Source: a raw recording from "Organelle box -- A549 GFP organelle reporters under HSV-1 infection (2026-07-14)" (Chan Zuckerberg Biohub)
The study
Live A549 human lung adenocarcinoma cells, each well carrying one GFP-tagged organelle marker, are left uninfected or given mCherry-tagged herpes simplex virus 1 (HSV-1) at MOI 3 and imaged on a spinning-disk confocal.

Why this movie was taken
It is one of 32 infected fields (wells C3, D3) with this marker; 18 uninfected fields (A3, B3) are controls. The collection records organelle reporters with and without virus; nobody chose this field for what it shows. Top left: GFP, listed as ATG101 (autophagosome formation sites), but the name is doubtful: the pattern matches EDC4 (P-bodies) on the archive's other plates, so lines may have been swapped. Top right: label-free phase, one plane. Bottom left: viral mCherry, which fills infected cells, one plane. Bottom right: Hoechst (DNA), one plane. Seven frames at 0, 3, 6, 9, 12, 15 and 18 h after virus addition; 0.351 µm per pixel. GFP is a maximum projection that may not span the cells' depth. Fluorescence is reduced in size, at gamma 0.7 and fixed contrast; bright parts may saturate. Bleaching, drift and focus are uncorrected. Cells can move, divide or detach unseen between frames.

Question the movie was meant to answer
Do the GFP pattern, cell shape, nuclei and viral mCherry signal change over 18 h after virus addition, and if so when and in which cells?

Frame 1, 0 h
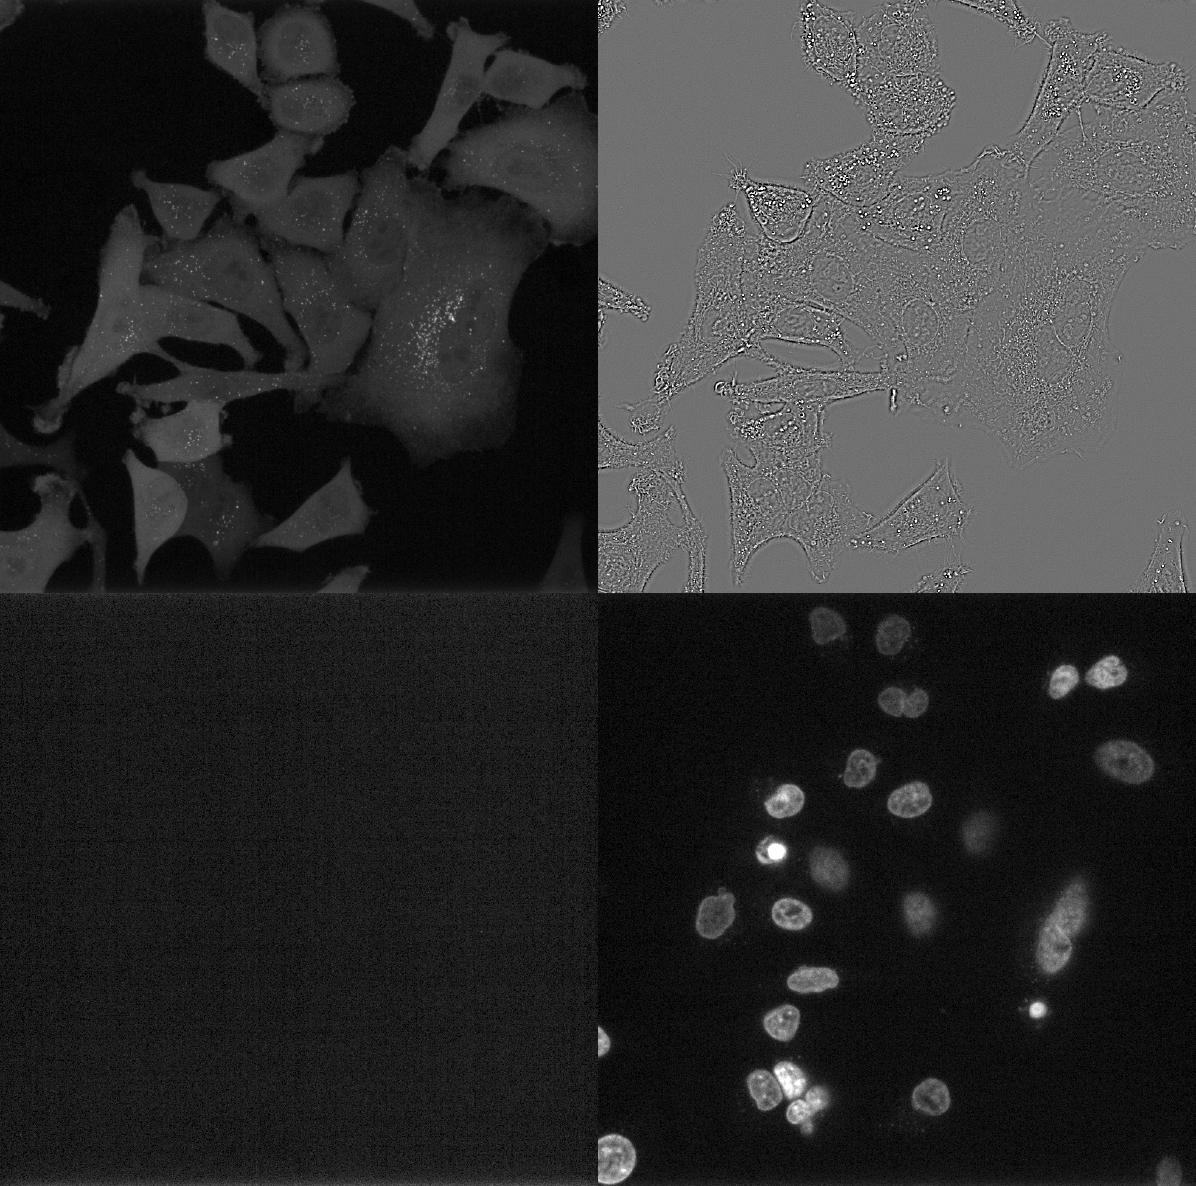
These A549 lung carcinoma cells are an adherent epithelial line in which HSV-1 can run its lytic cycle: capsids deliver DNA to the nucleus, viral genes are transcribed there in sequence, and progeny assemble while host RNA and protein production is curtailed. The virus carries mCherry, so that signal should report viral gene expression cell by cell. The GFP protein is either ATG101, part of the ULK1 complex that starts autophagosomes, or, perhaps more likely, EDC4, a scaffold of the decapping machinery in P-bodies. Either could form small puncta over a diffuse cytosolic pool, so this frame cannot settle its identity.

At virus addition the cells look uninfected: none has mCherry above background, as expected before viral expression. Most are flat or spindle-shaped and well attached, with oval interphase nuclei whose dark patches are probably nucleoli. The GFP protein is mostly diffuse, with scattered cytoplasmic puncta. One very large, spread cell, apparently binucleate, holds a far denser group beside its nuclei, so cells differ before infection takes hold. A few compact, intensely Hoechst-stained bodies, one pressed against a nucleus, are probably dying cells or engulfed remnants. Such death predates any viral effect and must be discounted later.

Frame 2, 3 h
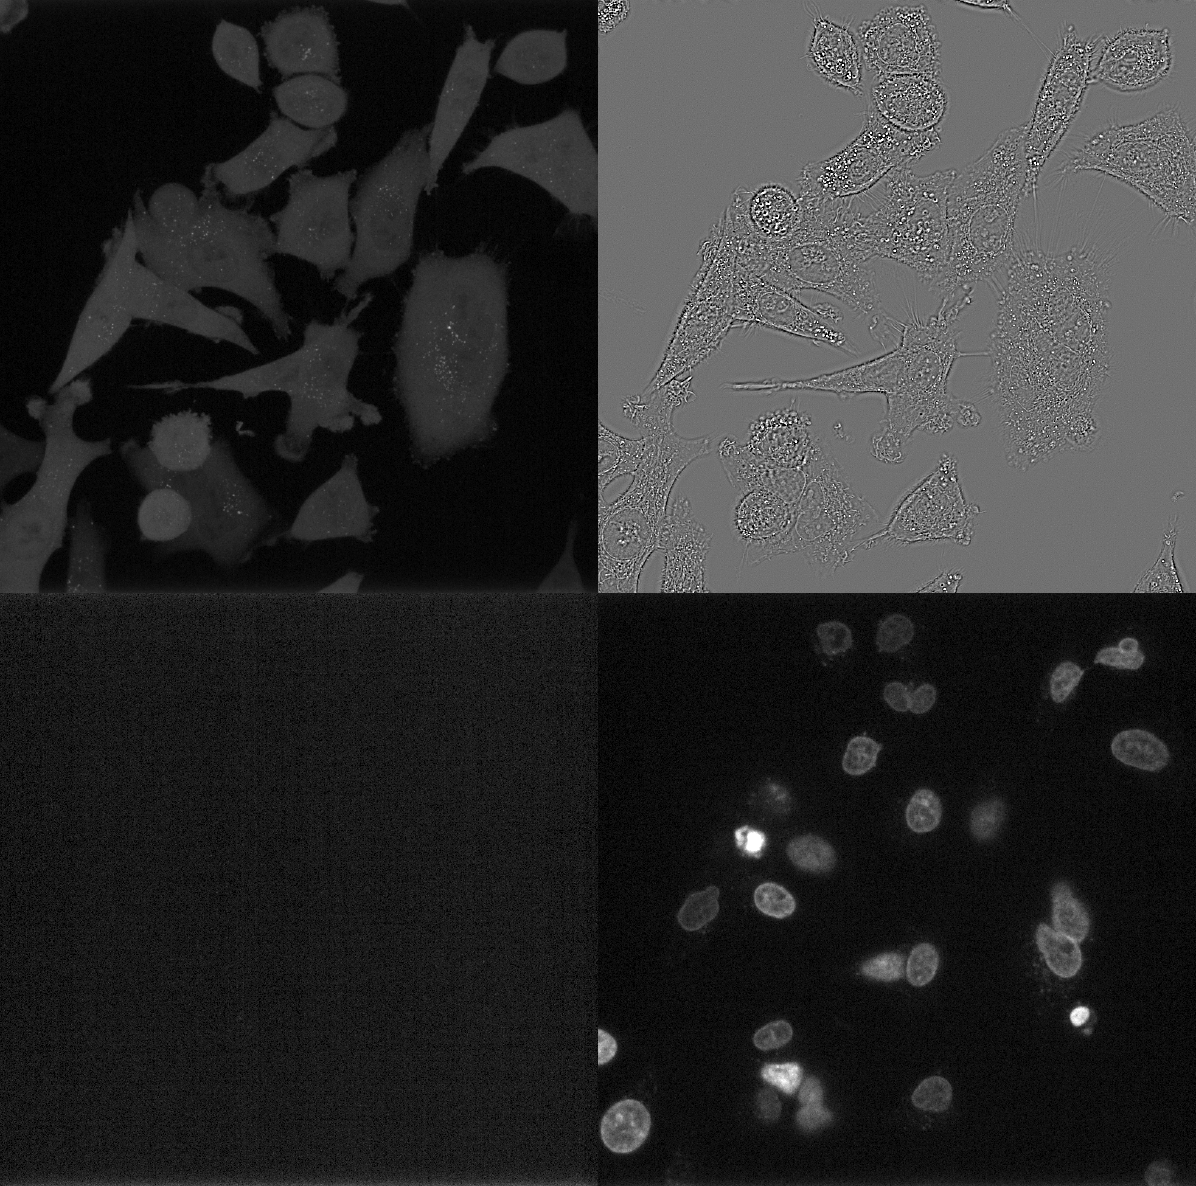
Many cells are losing their spread, adherent shape before any viral reporter is detectable. The large binucleate cell has pulled in to a much narrower body, leaving thin, probable retraction fibres where its edge used to be attached, and gaps have opened between it and its former neighbours. Others have rounded up, including two at the lower left that look dense in GFP, probably because they are thicker. The imaged nuclei of the rounded cells show no metaphase plates, so mitosis is not an obvious explanation.

The area covered by cells falls by about a fifth here, while uninfected fields spread further (up 6–23%), so ordinary handling stress is an unlikely cause. Exposure to virus probably weakens adhesion before mCherry is visible. In fibroblasts, the shutoff nuclease vhs arrives inside the virion and later reduces transcription of adhesion genes (PMC7925104), but this movie does not report mechanism.

Puncta are sparser and dimmer in several cells, notably the dense group in the binucleate cell. Uninfected cells lose puncta just as sharply over the same 3 h, so this fall cannot be credited to virus; bleaching or recovery from the start of imaging could cause it in both. Most nuclei remain intact, some with a sharper Hoechst rim; in the absence of mCherry, chromatin margination by virus is not established.

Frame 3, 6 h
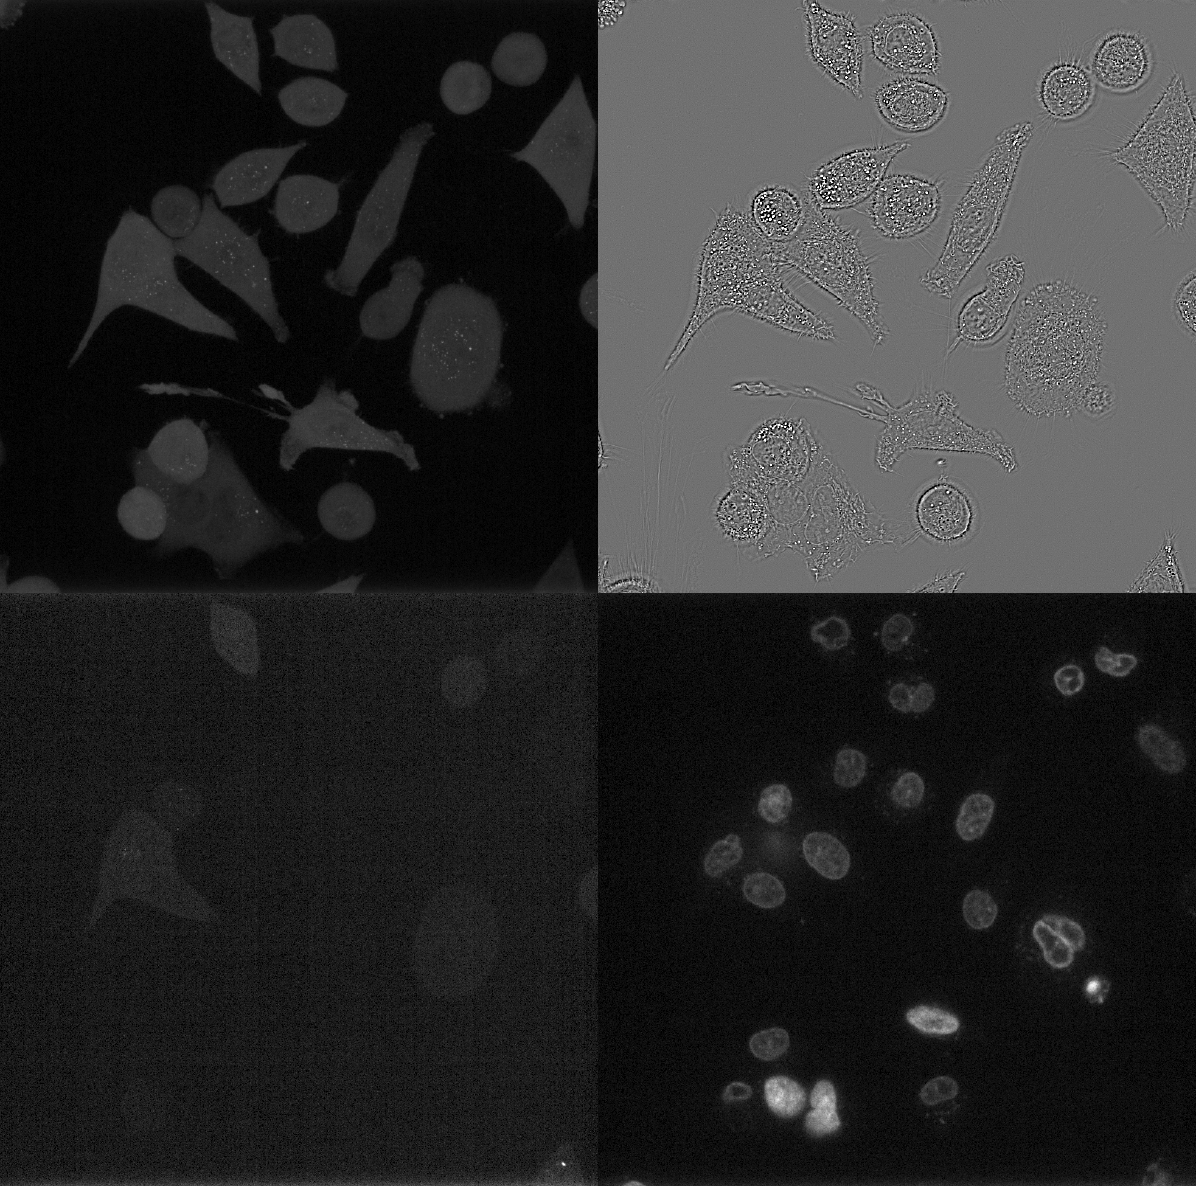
Viral gene expression has become detectable, unevenly. Faint mCherry now fills the upper spindle cell, both newly rounded upper-right cells (the left one more strongly), the two-armed cell and, more weakly, the binucleate cell and the round cell touching the two-armed cell. In the two-armed cell and that round neighbour a few mCherry specks already stand out over the nuclei, so nuclear foci can accompany reporter onset. Others remain near background, perhaps because genomes arrived or began expression at different times; some may be uninfected.

Contraction has spread: cells now cover about half their starting area, whereas uninfected fields have kept expanding, so it belongs to virus exposure. It still does not track the reporter cell by cell: the two-armed cell is mCherry-positive yet still spread, whereas a formerly triangular cell is round without clear mCherry.

The spindle cell, the upper-right round cells and the binucleate cell now have Hoechst-rimmed nuclei with darker interiors, and one of the two round lower-left cells shows a small rimmed nucleus, with at most a trace of mCherry. This fits chromatin pushed outward by growing viral replication compartments, making margination likelier than at 3 h.

GFP puncta are fewer in the contracting binucleate cell but persist there and in the two-armed cell, so viral expression has not abolished them. Uninfected cells have also lost many puncta by this time, so the decline need not be viral.

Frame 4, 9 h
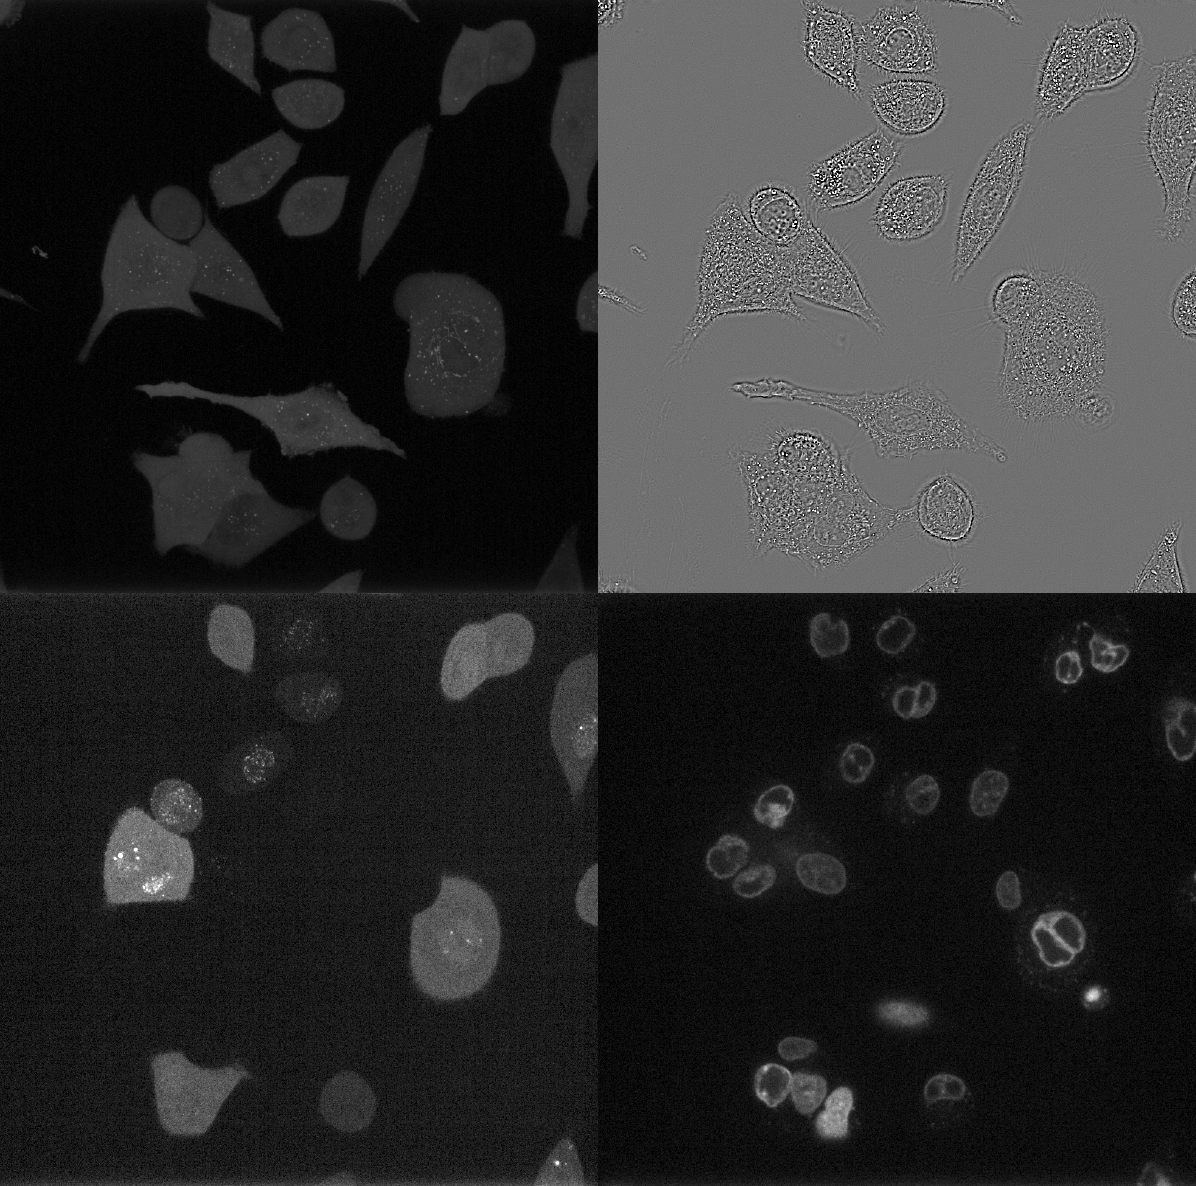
Viral expression has accelerated sharply. The upper spindle cell, the upper-right pair, the two-armed cell and the binucleate cell now fill with mCherry, as does one lower-left cell. Sharp notches remain where unlabelled neighbours press in, so these infected cells have not fused with them. The two-armed cell, the right-edge cell and several weaker cells also concentrate mCherry in puncta over their nuclei, perhaps at replication or capsid-assembly sites. The two-armed cell's tapered neighbour shows its first few faint specks while its cytoplasm is still near background, and the binucleate cell has a few small nuclear foci within a diffuse fill. Foci can therefore precede visible filling in some cells, although other strongly filled cells show none.

Most mCherry-positive nuclei have bright Hoechst rims and dark interiors, some crossed by a chromatin septum, strengthening the case for replication compartments displacing host chromatin; comparable rims are absent from uninfected nuclei at this time. Several mCherry-negative cells keep more evenly stained nuclei.

Contraction has paused rather than deepened. The upper-right pair has spread modestly again and one lower-left cell markedly so, while mCherry rose, so rounding is not a one-way viral effect. The binucleate cell shows more and brighter GFP puncta around its nuclei, some joined into curved threads, so its earlier loss was not lasting; reassembly or altered cell height could explain this.

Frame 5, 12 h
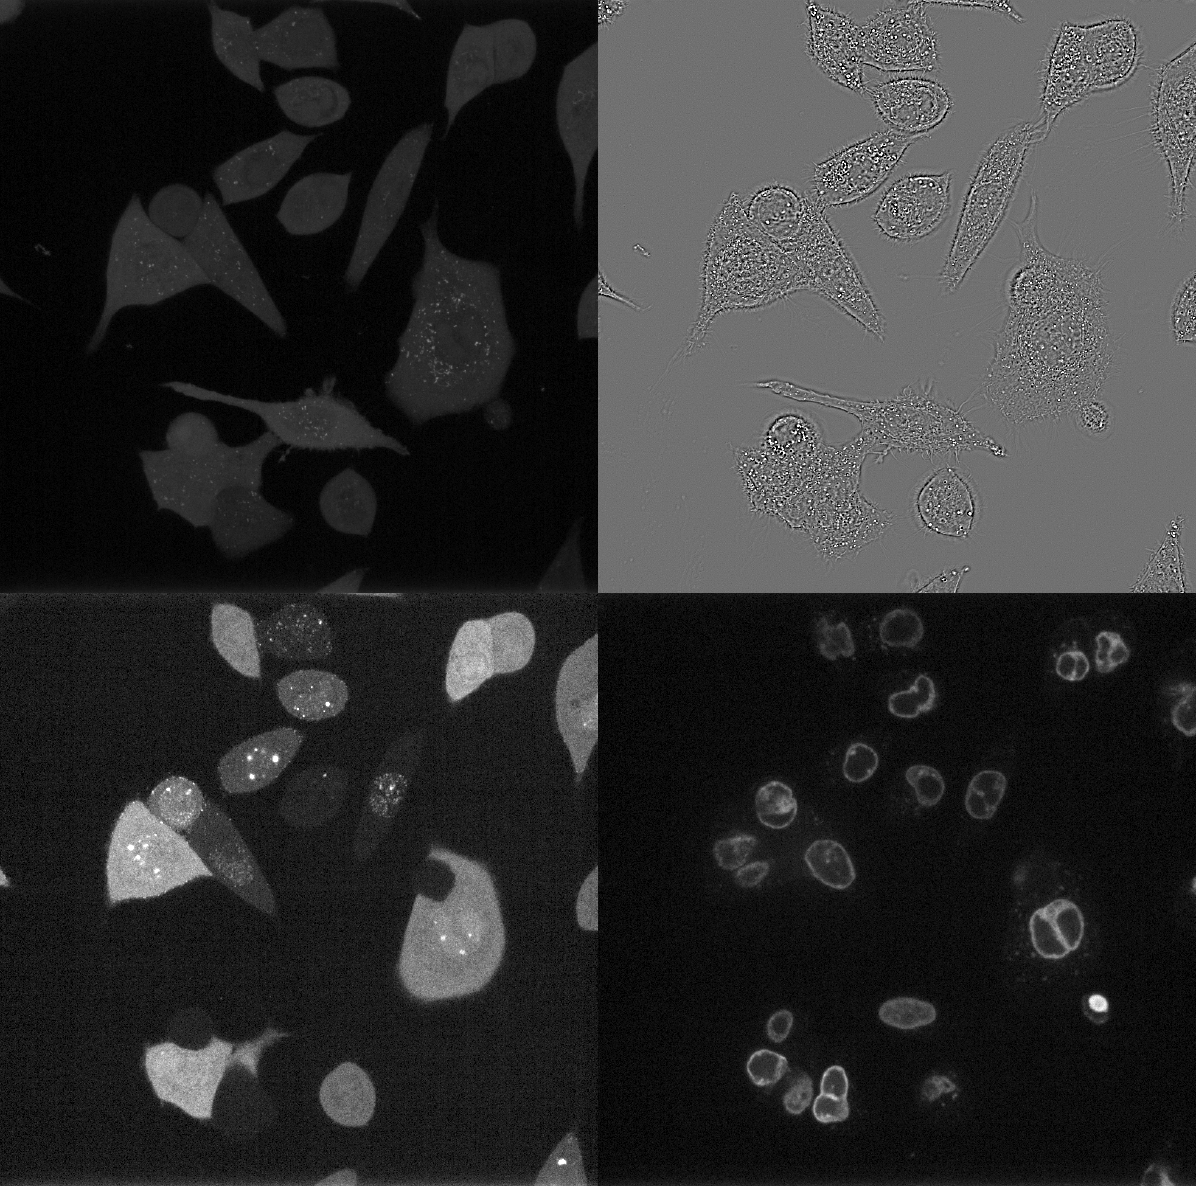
More cells have started late viral expression while advanced cells reorganise their nuclei. The central spindle cell and the two-armed cell's tapered neighbour now carry fine mCherry speckles over their nuclei; the neighbour had only a few faint specks at 9 h. Weak diffuse mCherry is also newly clear in an oval cell near the spindle cell, in the small cell notched into the binucleate cell and in two lower-left cells. These late starters may be slow, or infected by progeny of the first cells. The spindle cell's formerly even chromatin has gained a rim and dark lobes, so margination accompanies reporter onset in this cell.

In the two-armed cell and the elongate punctate cell just above it, many fine mCherry puncta have given way to fewer, larger foci. Such coarsening resembles replication compartments, which coalesce as they grow in other cells (PMC8123221), though aggregates of a tagged viral protein remain possible (PMC3432071). The uppermost punctate cell and an oval cell below it now also have puncta toward their edges. These could be outgoing particles or viral protein aggregates; a single plane cannot prove egress. The binucleate cell is diffusely filled yet has three or four nuclear foci, so the patterns overlap; several other filled cells still lack foci.

The binucleate cell has partly re-spread and holds abundant GFP puncta despite strong mCherry, arguing against sustained puncta loss. Diffuse GFP dims in infected cells, and by about 14% in the mCherry-negative elongated cell, but holds steady in uninfected fields. Bleaching alone therefore fits poorly; reduced host protein synthesis, perhaps starting before visible reporter, is likelier.

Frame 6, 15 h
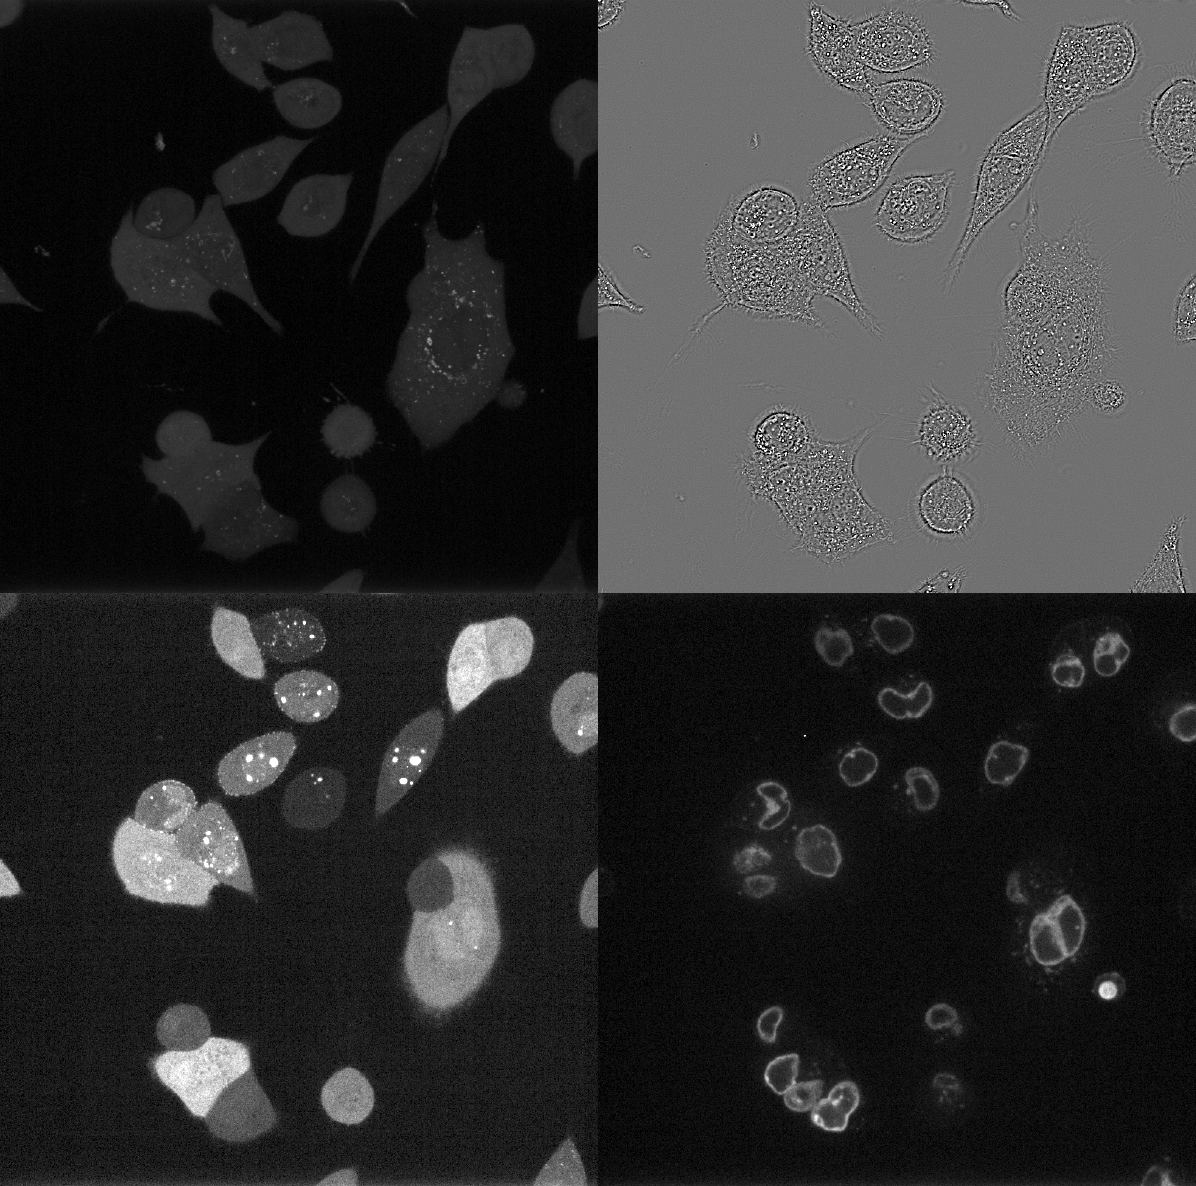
The late-starting infections are maturing: in the central spindle cell and the two-armed cell's tapered neighbour, fine mCherry speckles have become fewer, larger foci over the nuclei within 3 h. The spindle cell's dark nuclear lobes have also merged into one cleared interior, consistent with replication compartments coalescing. Puncta now line the edges of the tapered cell, its round neighbour and the upper punctate cells, making virus particles at the surface more plausible, though release is not shown.

The two lower-left cells whose mCherry was barely detectable at 12 h have brightened roughly seven- to eightfold, still diffusely and without visible foci, suggesting that this pattern can arise from onset rather than after foci disperse. Their sharp borders and unequal signal still argue against fusion.

The elongated cell, still close to mCherry background, has collapsed into a ball with retraction fibres, and its nucleus is smaller and rimmed, not mitotic. Uninfected fields stay spread and their nuclei lack such rims, which makes pre-reporter infection likelier than stress. The binucleate cell stays spread with prominent perinuclear GFP puncta that have brightened further, so they withstand strong viral expression.

